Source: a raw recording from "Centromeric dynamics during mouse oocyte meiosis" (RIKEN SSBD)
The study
The collection consists of confocal time-lapses of mouse oocytes in meiosis, made to examine SUMO, PIAS ligases, Sgo2 and PP2A at centromeres, and centromeric cohesion. It includes Sgo2+/+ and Sgo2-/- oocytes, expressing either mNeonGreen-CENP-C or a CENP-C fusion carrying dominant-negative PIAS1.

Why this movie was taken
It is one recording of many, of an Sgo2+/+ oocyte expressing mNeonGreen-CENP-C without the PIAS1 fusion, and one of two from its session, probably consecutive parts. Left panel: fluorescence, a maximum projection of 21 planes 1.2 µm apart, so depth is lost and overlapping spots can merge; green is mNeonGreen-CENP-C (targets kinetochores), magenta is H2B-mCherry (chromosomes). Right panel: transmitted light, middle plane only. Field 30 µm, 0.068 µm per pixel. 243 frames about 1.81 min apart, from 0 to 437.5 min; 39 are missing and black. The meiotic stage at the first frame is not recorded, so time 0 is only the start of recording. Jumps of the whole field are probably microscope re-centring. Images are smoothed, gamma 0.8, with fixed contrast per channel; bleaching is uncorrected. The recording was not selected for what it shows and may be uneventful.

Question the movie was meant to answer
How do the kinetochores and chromosomes of an Sgo2+/+ oocyte behave over the recorded part of meiosis, and does their arrangement change?

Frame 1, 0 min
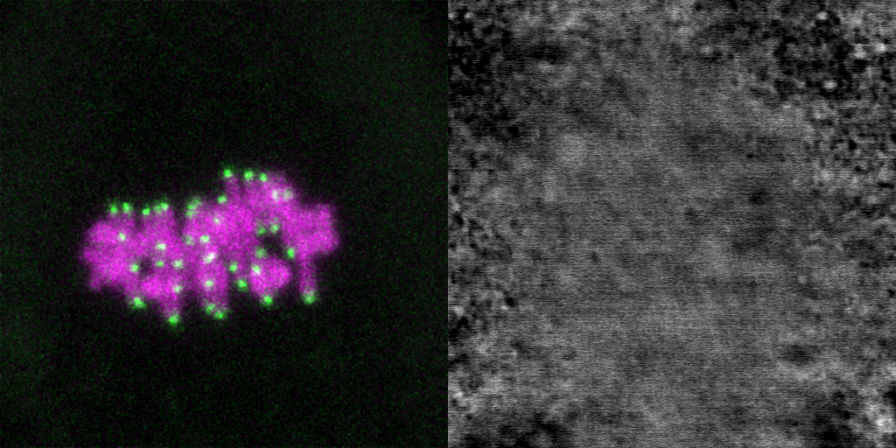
This mouse oocyte is most likely in meiosis I, in late prometaphase or metaphase I, with its chromosomes gathered into a broad plate. A mouse oocyte carries 20 bivalents, each a pair of homologous chromosomes held together by crossovers and arm cohesin. The two sister kinetochores of each homolog normally act as one unit, so spindle microtubules pull homologs, not sisters, toward opposite poles. At anaphase I, separase cleaves Rec8 cohesin on the arms, while Sgo2 with PP2A protects it at centromeres until meiosis II. This oocyte has Sgo2 and lacks the PIAS1 fusion, so it probably serves as a reference for how kinetochores and chromosomes behave with protection intact.

The stage is read from the arrangement: many mNeonGreen-CENP-C spots cap the tips of H2B-mCherry-labelled chromosomes along both long edges of the plate, as expected for stretched bivalents with homologous kinetochores facing opposite poles. Other spots lie over the chromatin, from bivalents tilted, incompletely aligned or merely overlapping in the projection. Some tips carry close spot pairs, which could be sister kinetochores or neighbouring chromosomes. The spindle is unlabelled, but granules are sparse around the plate in transmitted light, probably because the spindle excludes organelles. Whether every bivalent is correctly attached cannot be judged here.

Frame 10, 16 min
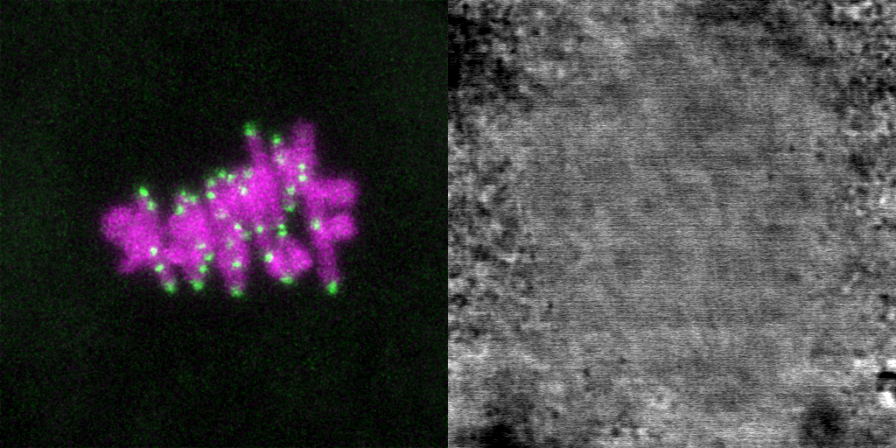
Meiosis I remains before anaphase: the bivalents shift against one another, but no homologs part. Microtubule pulling and turnover at kinetochores, together with pushing on the arms, probably keep adjusting each bivalent while arm cohesin holds the homologs together. Many CENP-C spots still cap chromosome tips on both long sides of the plate, joined by continuous chromatin, and no chromosome-free gap opens across its middle.

The plate is less even than at the start. From about 11 min, the chromosomes at one end spread into distinct rods, some reaching further poleward, so that side of the plate becomes stepped and slanted. One of these rods ends without a clear CENP-C spot. Mouse chromosomes are telocentric, so this is probably a distal arm end rather than a kinetochore being pulled. The new slant could mean incomplete alignment, but spindle rotation or tilt under the projection could add to it.

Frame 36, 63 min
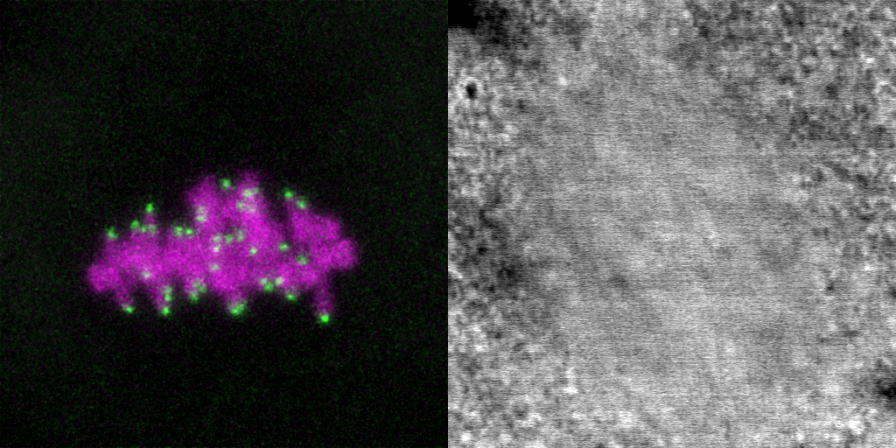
The oocyte stays in meiosis I before anaphase, and its bivalents rearrange before packing into a somewhat tighter plate. Individual bivalents make excursions and return: a ring-shaped one, probably held by two crossovers, juts poleward at about 40 min, is drawn back by 47 min, and is lost in the mass by 63 min. A CENP-C-tipped chromosome on the opposite side retreats too. Opposing kinetochore pulls and pushing on the arms probably drive these movements.

Clefts at 40-47 min run roughly pole to pole, so they separate neighbouring bivalents rather than homologs. At one end, two bivalents seem to lie stacked along the spindle axis, each with a side arm lacking CENP-C, probably the distal arms beyond a crossover. By 63 min they overlap more, and the plate spans about 10 µm pole to pole, down from about 13 at 40 min. This suggests better alignment, though a changed tilt could contribute, and one side still bulges.

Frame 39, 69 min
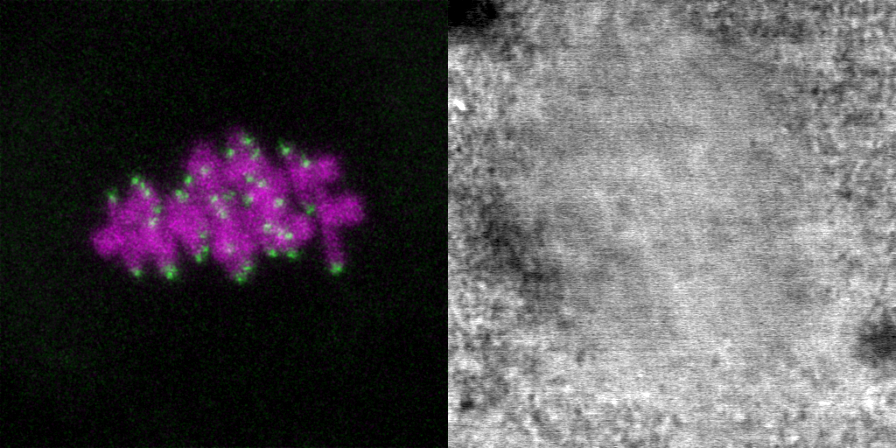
The oocyte remains before anaphase I, and its bivalents loosen sideways again, so the tighter packing of the previous interval was not the start of steady compaction. At 65 min, about half of the plate briefly becomes more regular: its CENP-C spots form a nearly level row facing one pole, opposite spots facing the other. By 69 min, that row is broken by a cleft between neighbouring chromosome groups. The cleft runs roughly pole to pole, so it need not mean loss of cohesion. Probably, kinetochore pulling and arm pushing still outweigh any lasting order, though a tilting spindle could also disturb the row.

At the opposite end, the two stacked side arms lacking CENP-C move apart and a notch opens between them. The lower bivalent still keeps a stretched, CENP-C-capped arm, consistent with sustained tension. The plate still spans about 10 µm pole to pole, and the bulge persists, so alignment has not clearly improved.

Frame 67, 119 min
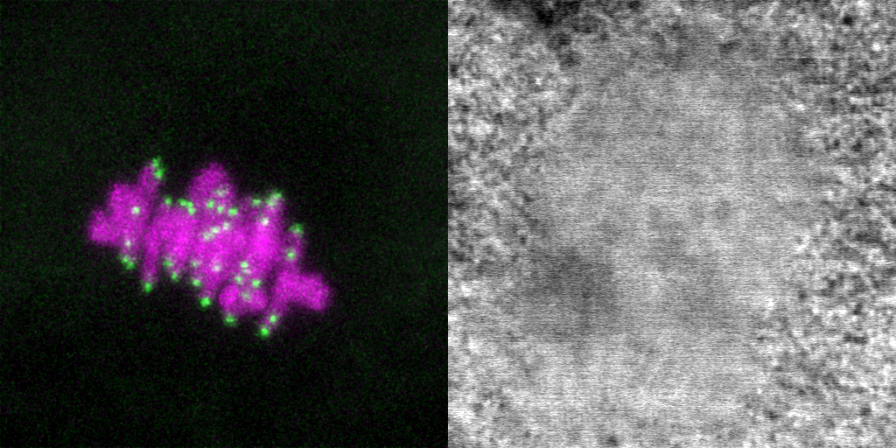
The oocyte remains before anaphase I, and its bivalents pass through a loose state into their most parallel arrangement so far. At 103 min the plate is deep, about 12 µm pole to pole, with clefts between neighbours and a ring-like bivalent bulging poleward. By 119 min most of the mass has drawn in and more CENP-C spots line its two edges. Near one end, a thin, roughly 8 µm rod carries CENP-C at both tips, as expected of a bivalent whose homologs are pulled toward opposite poles while arm cohesion holds.

At the other end, the stacked side arms lacking CENP-C merge into one lobe; the two bivalents have probably slid to the same level, closing the earlier notch. Such levelling suggests better balanced kinetochore pulling and arm pushing. The plate now slants, and several rods slant with it, so the spindle has probably rotated, and altered tilt may exaggerate the order. Two bulges persist, so alignment is incomplete.

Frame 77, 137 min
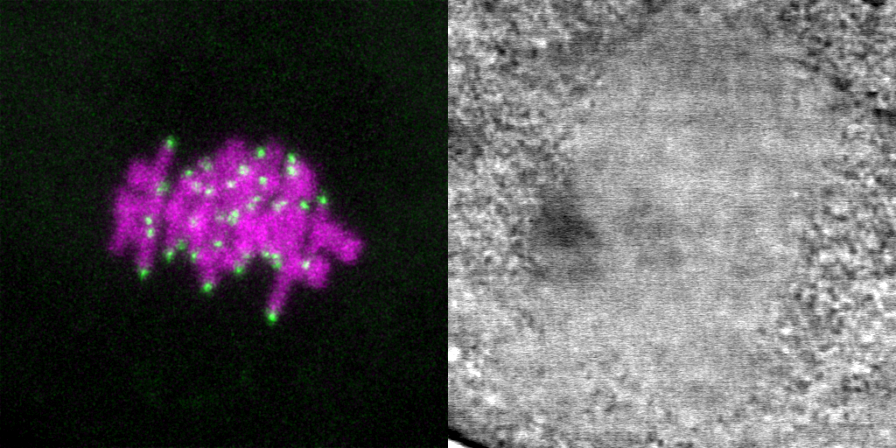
The oocyte remains before anaphase I, and the parallel order seen at 119 min does not last. The bivalents stay largely parallel until about 125 min. By 137 min the central mass is rounder and its CENP-C spots are scattered over the chromatin, while the slant eases. The spindle has probably rotated and tilted, showing the plate more obliquely, though real misalignment could contribute.

One kinetochore is probably under a sustained poleward pull: from 128 min a CENP-C-capped arm juts out, and by 137 min it reaches about 3 µm beyond the mass. The spot beside it falls behind, more likely a neighbouring chromosome's kinetochore than a separated sister. At the other end, a rod about 9 µm long carries CENP-C at both tips beside a cleft, consistent with a stretched bivalent whose arm cohesion holds.

The side arms lacking CENP-C part again at 123 min and merge by 125 min, so the levelling inferred at 119 min was transient or partly overlap.

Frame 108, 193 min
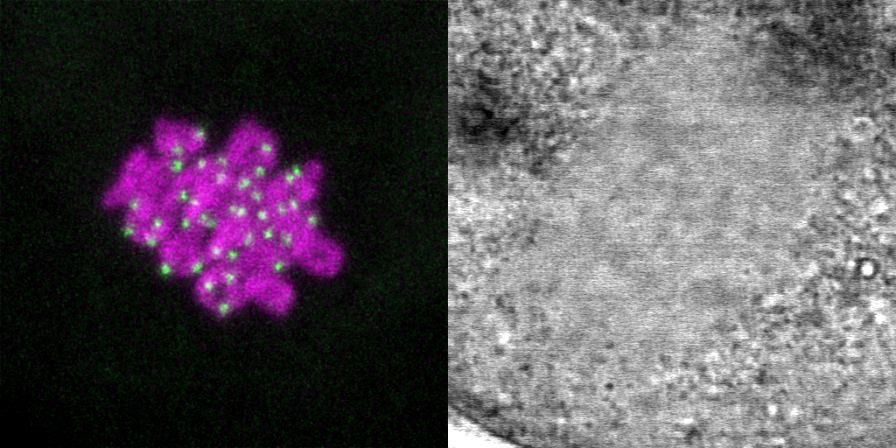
The oocyte remains before anaphase I: no two homolog sets part, and its plate passes through an ordered side view before the spindle probably turns and tips toward the viewer. The plate's slant fluctuates between about 10° and 25° until 175 min and deepens to 30-35° only by 184-193 min. The organelle-poor zone also comes to lie obliquely, roughly across the plate, as a turning spindle would predict.

The long CENP-C-capped arm still juts out at 148 min, draws in by 154, and an arm stands out there again by 166, so its poleward pull is not steady. At 172-175 min most of the plate packs to about 6-8 µm pole to pole, kinetochores line both edges with few left in the middle, and capped arms reach toward both poles. By 193 min these rods are no longer visible, the mass is rounder, and most CENP-C spots lie inside its edge. Loss of rods on both sides at nearly the same time favours foreshortening over separate kinetochore retractions, although true disorder could add to it. The lobes around the rim, several without CENP-C at their ends, are then probably distal arms splayed out from the spindle axis.

One rounded bivalent bulges from the edge by 184 min and looks ring-like with several CENP-C spots at 193 min, perhaps a two-crossover bivalent, though overlapping neighbours could mimic it. In this view, alignment can no longer be judged well.

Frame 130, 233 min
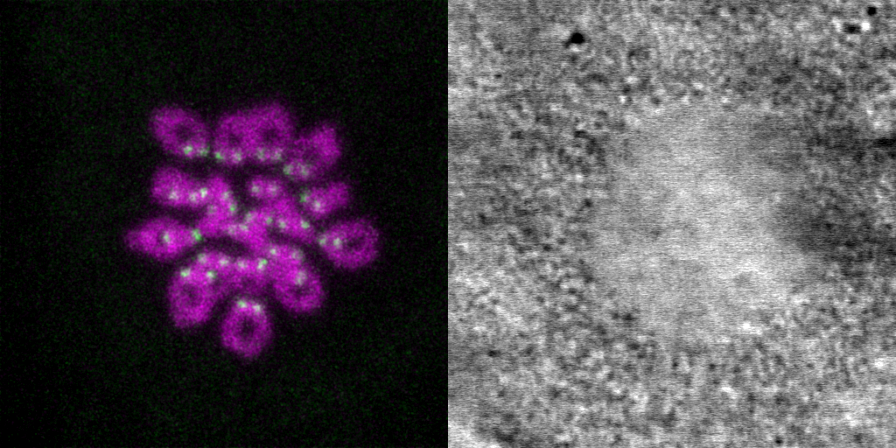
The oocyte is still before anaphase I, and its spindle has probably turned until one pole nearly faces the viewer. The bivalents spread into a rosette about 17 µm across by 233 min, with chromatin arms radiating outward and CENP-C toward their inner ends, while the organelle-poor zone becomes rounder. Rolling of the whole oocyte could give the same view.

From about 226 min, and most clearly at 233, many CENP-C spots form pairs about 1-2 µm apart, offset in much the same direction. The shared offset shrinks to a little over 1 µm by 231 min while its direction turns, as expected when a tilted axis swings close to the line of sight. The pairs are therefore probably homologous kinetochores, one above the other in depth, seen slightly off the spindle axis. This supports bi-orientation and favours foreshortening over disorder at 193 min. The chromosome-free lanes run roughly along that offset and each side keeps paired spots, so neighbouring bivalents part, not homologs.

At least six rim chromosomes are now rings, so a ring in this view is weaker evidence for two crossovers than suggested at 193 min; splayed arms might also produce it. Alignment in depth remains hidden.

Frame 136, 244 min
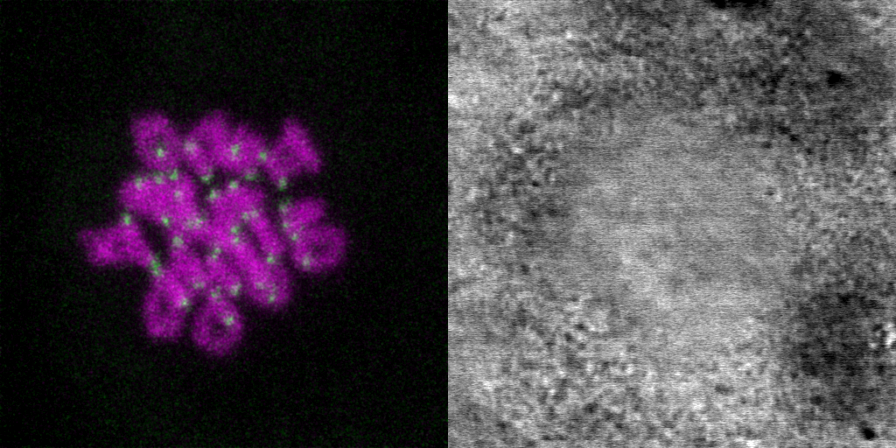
The oocyte remains before anaphase I, and its spindle is probably swinging and tipping back from the end-on view. If the CENP-C pairs are homologous kinetochores stacked in depth, tilting should spread them apart along one shared, turning direction, and this is what they do. By 237 min many pairs have turned together to lie obliquely, and by 244 min their spacing has grown: at one rim ring from about 1.7 to 3 µm, and at the neighbouring bivalent with a CENP-C spot on each shoulder from about 2 to 3.5 µm. This strengthens the reading of bi-oriented homologs, since sister kinetochores would not normally part so far in meiosis I.

Real stretching could contribute, but several rings stay closed and chromatin still bridges the paired spots, so homolog separation is not indicated. The lanes between bivalents turn with the pairs. One rim bivalent now ends in two prongs without CENP-C, probably distal arms splaying beyond a crossover.

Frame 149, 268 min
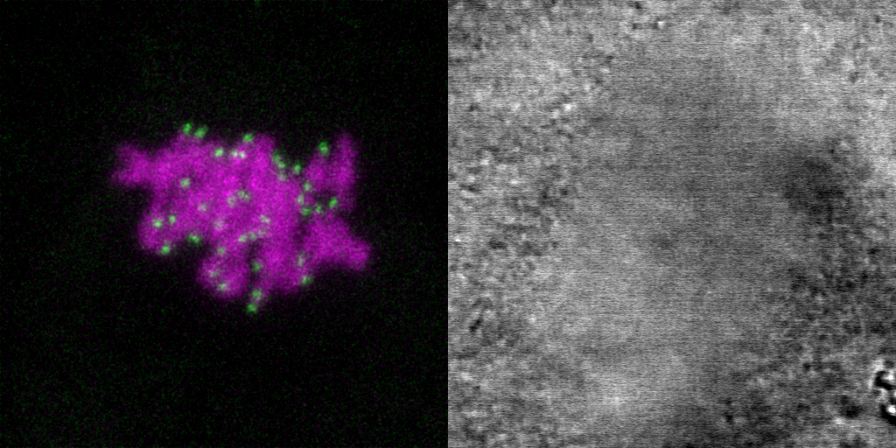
The oocyte remains before anaphase I, and its spindle has probably kept tipping, bringing the plate from near end-on to an oblique side view. The rosette's rings and lanes are still clear at 255 min, fade from about 260, and are mostly lost by 268. By 268 min the chromosome mass is still about 17-18 µm long but only about 12-13 µm deep, down from about 16-17, as expected of a disc turning about one axis. Many CENP-C spots now line two opposite edges, some just beyond the chromatin, as kinetochores leading their homologs poleward would. The organelle-poor zone also lengthens roughly across the plate.

The lobes without CENP-C now point sideways from both ends, supporting the reading of rim lobes as distal arms splayed away from the spindle axis.

Chromatin stays continuous between the two CENP-C-lined edges, so homologs have not parted. Spots still over the chromatin and a notched edge may reflect remaining tilt or incomplete alignment.

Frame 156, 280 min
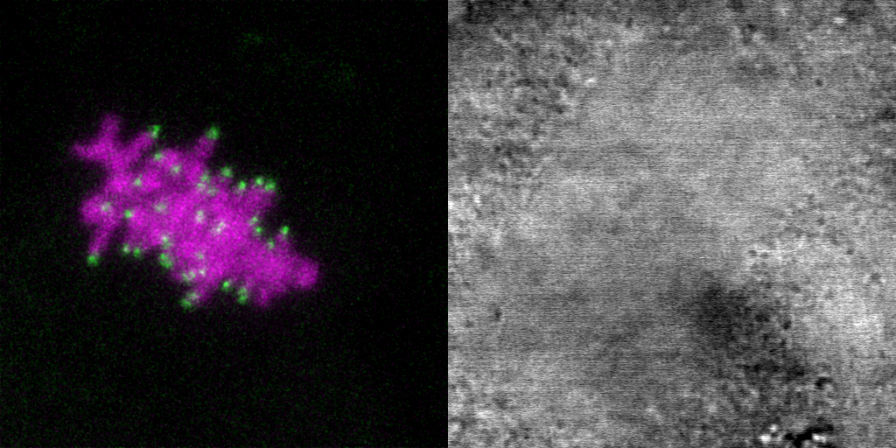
The oocyte remains before anaphase I, and its bivalents are seen in one of the clearest side views so far as the spindle tips further into the imaging plane. By 269 min, parallel CENP-C-capped rods replace much of the overlapping mass. By 275 min, the plate has turned about 20° and narrowed to roughly 8-10 µm pole to pole, while staying about 17 µm long. CENP-C spots line both long edges, and the organelle-poor zone lies obliquely across the plate, so most bivalents are probably bi-oriented near the equator. Granules beyond one end shift in the same rotational sense, so the whole oocyte may have rolled.

From 277 min, a CENP-C-capped arm near one end extends about 3 µm from the mass, consistent with poleward tension. The neighbouring forked bivalent carries CENP-C on one visible arm but not on its two side prongs, supporting their reading as distal arms beyond a crossover. Chromatin still bridges the two edges, so homologs have not parted. Central CENP-C spots may reflect residual tilt or incomplete alignment.

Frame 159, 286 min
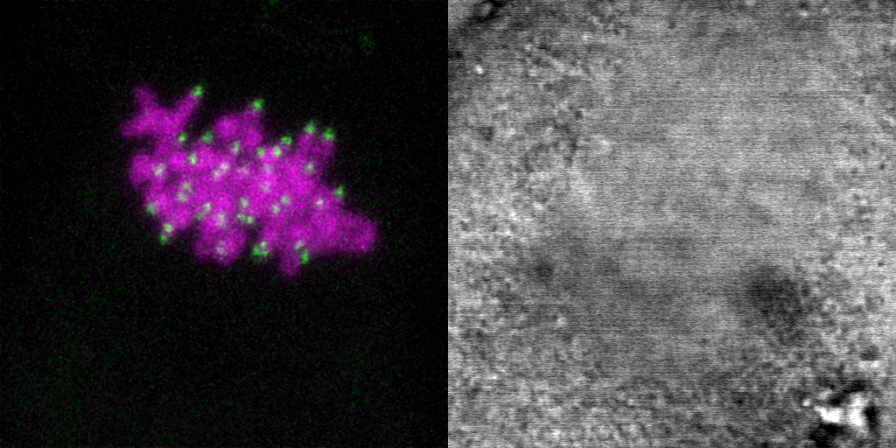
The oocyte remains before anaphase I, and its spindle has probably begun to tip out of the imaging plane again, so the clear side view of 275-280 min is lost. The change is gradual: by 284 min the lower long edge turns lobed, and by 286 min more CENP-C spots lie over the chromatin, one inside a rounded lobe with no kinetochore at its rim. The CENP-C-capped arm below the forked bivalent shortens into the mass, while the plate keeps its length. Real disorder could contribute. Chromosomes and granules shift together by several micrometres, so this is movement of the oocyte or field rather than spindle migration.

Some bivalents also move independently. On the upper edge, one CENP-C-capped arm leads its neighbour by about 2 µm at 284 min, but the two are nearly level by 286 min, probably from fluctuating kinetochore pull. The forked bivalent keeps its CENP-C-tipped arm and two bare prongs. Chromatin remains continuous across the plate, so homologs have not parted.

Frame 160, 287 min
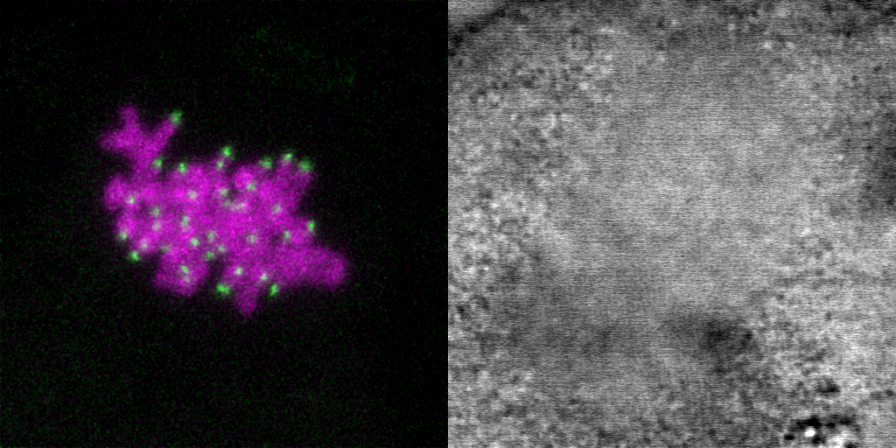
The oocyte remains before anaphase I, and individual bivalents keep adjusting while the plate as a whole holds its tilt and length. On the upper long edge, the most protruding CENP-C-capped arm draws back about 1 µm relative to its neighbours in under two minutes, leaving that row of kinetochores more level. The neighbouring tips and the forked bivalent hardly change, so a brief loss of poleward pull on this bivalent is more likely than spindle tilt, although turning of the arm in depth could contribute.

On the opposite edge, one tight CENP-C cluster resolves into spots about 1.5 µm apart, the outer one further poleward. These are probably kinetochores of overlapping bivalents sliding past each other rather than separating sisters. Beside them, a short chromatin prong without CENP-C protrudes further, probably a distal arm. The cleft there deepens only partway between neighbours, and chromatin still bridges the plate, so homologs have not parted.

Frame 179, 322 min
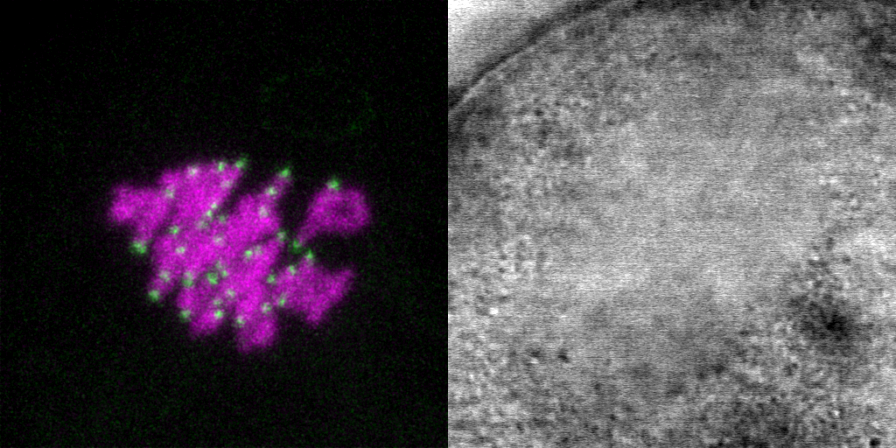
The oocyte remains before anaphase I. Its spindle has probably turned and partly tipped back into view, so the bivalents line up along a new oblique axis. From 293 min the CENP-C-capped rods and the lanes between them share this slant, and the forked bivalent settles against the plate. By 311 min its prongs have become one bare lobe, through levelling or foreshortening.

At the other end, a lane opens by 298 min and widens, and the chromosomes beyond it divide into two by 311-316 min. One is ring-like with a tapered arm, carrying CENP-C at both ends. These spots stay about 4.5 µm apart from 311 to 322 min, as expected of homologous kinetochores under steady tension while the crossover holds. Its neighbour ends in a bare arm.

A deep cleft at 311-316 min nearly crosses the mass but largely closes by 322 min. It runs parallel to the rods, so it parts neighbouring bivalents, not homologs. Arm pushing and kinetochore pulling probably still shuffle them sideways.

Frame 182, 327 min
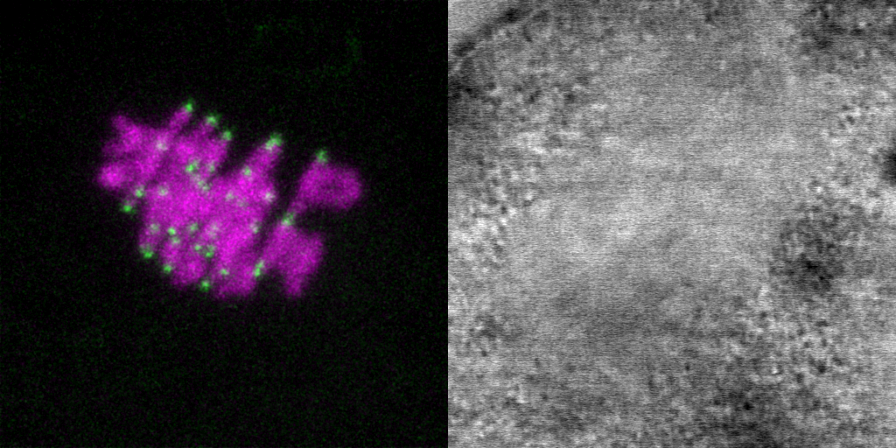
The oocyte remains before anaphase I, and several kinetochores lead their bivalents further poleward as neighbouring bivalents come apart sideways. On the upper edge, three CENP-C-capped arms now stand out as rods. The outermost advances about 2 µm relative to the plate and the next two progressively less, so local swinging or tilt may add to poleward pull. At that end the bare lobe forks again into two prongs, so its earlier merging was probably overlap or a passing levelling.

At the other end, a lane parallel to the rods sets two bivalents apart from the plate. The ring-like one keeps its CENP-C spots nearly 5 µm apart, indicating steady tension without homolog separation. Its neighbour, with spots about 4 µm apart, shifts so that facing kinetochores of the two overlap. They thus lie end to end along the spindle axis, spanning most of the plate's depth. Part of its 10 µm breadth therefore probably reflects offset bivalents, either misaligned or displaced by tilt, rather than extreme stretching.

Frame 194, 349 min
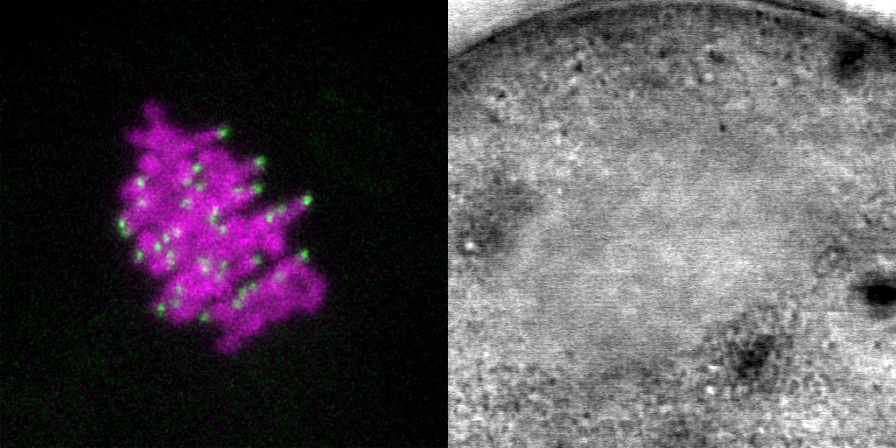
The oocyte remains before anaphase I. Its plate turns by roughly 20-25°, mostly after 338 min, and the dark granule clumps beside it swing in the same sense. The oocyte, or at least its cytoplasm, has therefore probably rolled with the spindle inside, rather than the spindle turning alone.

At 338 min CENP-C-capped rods and lanes stand out on both long edges, in a clear side view. By 349 min the edge opposite the longest arm is rounder, with more spots over chromatin, probably from tilt or overlap. On the other edge, two spots sharing a tip at 338 min are over 2 µm apart along the rod by 345 min. They are more likely kinetochores of neighbouring bivalents, one leading poleward, than separating sisters.

The two end-to-end bivalents close up and overlap, their facing CENP-C spots intermingling, so they have probably slid partly past each other. The lane beside them narrows at 334 min and reopens, but homologs have not parted.

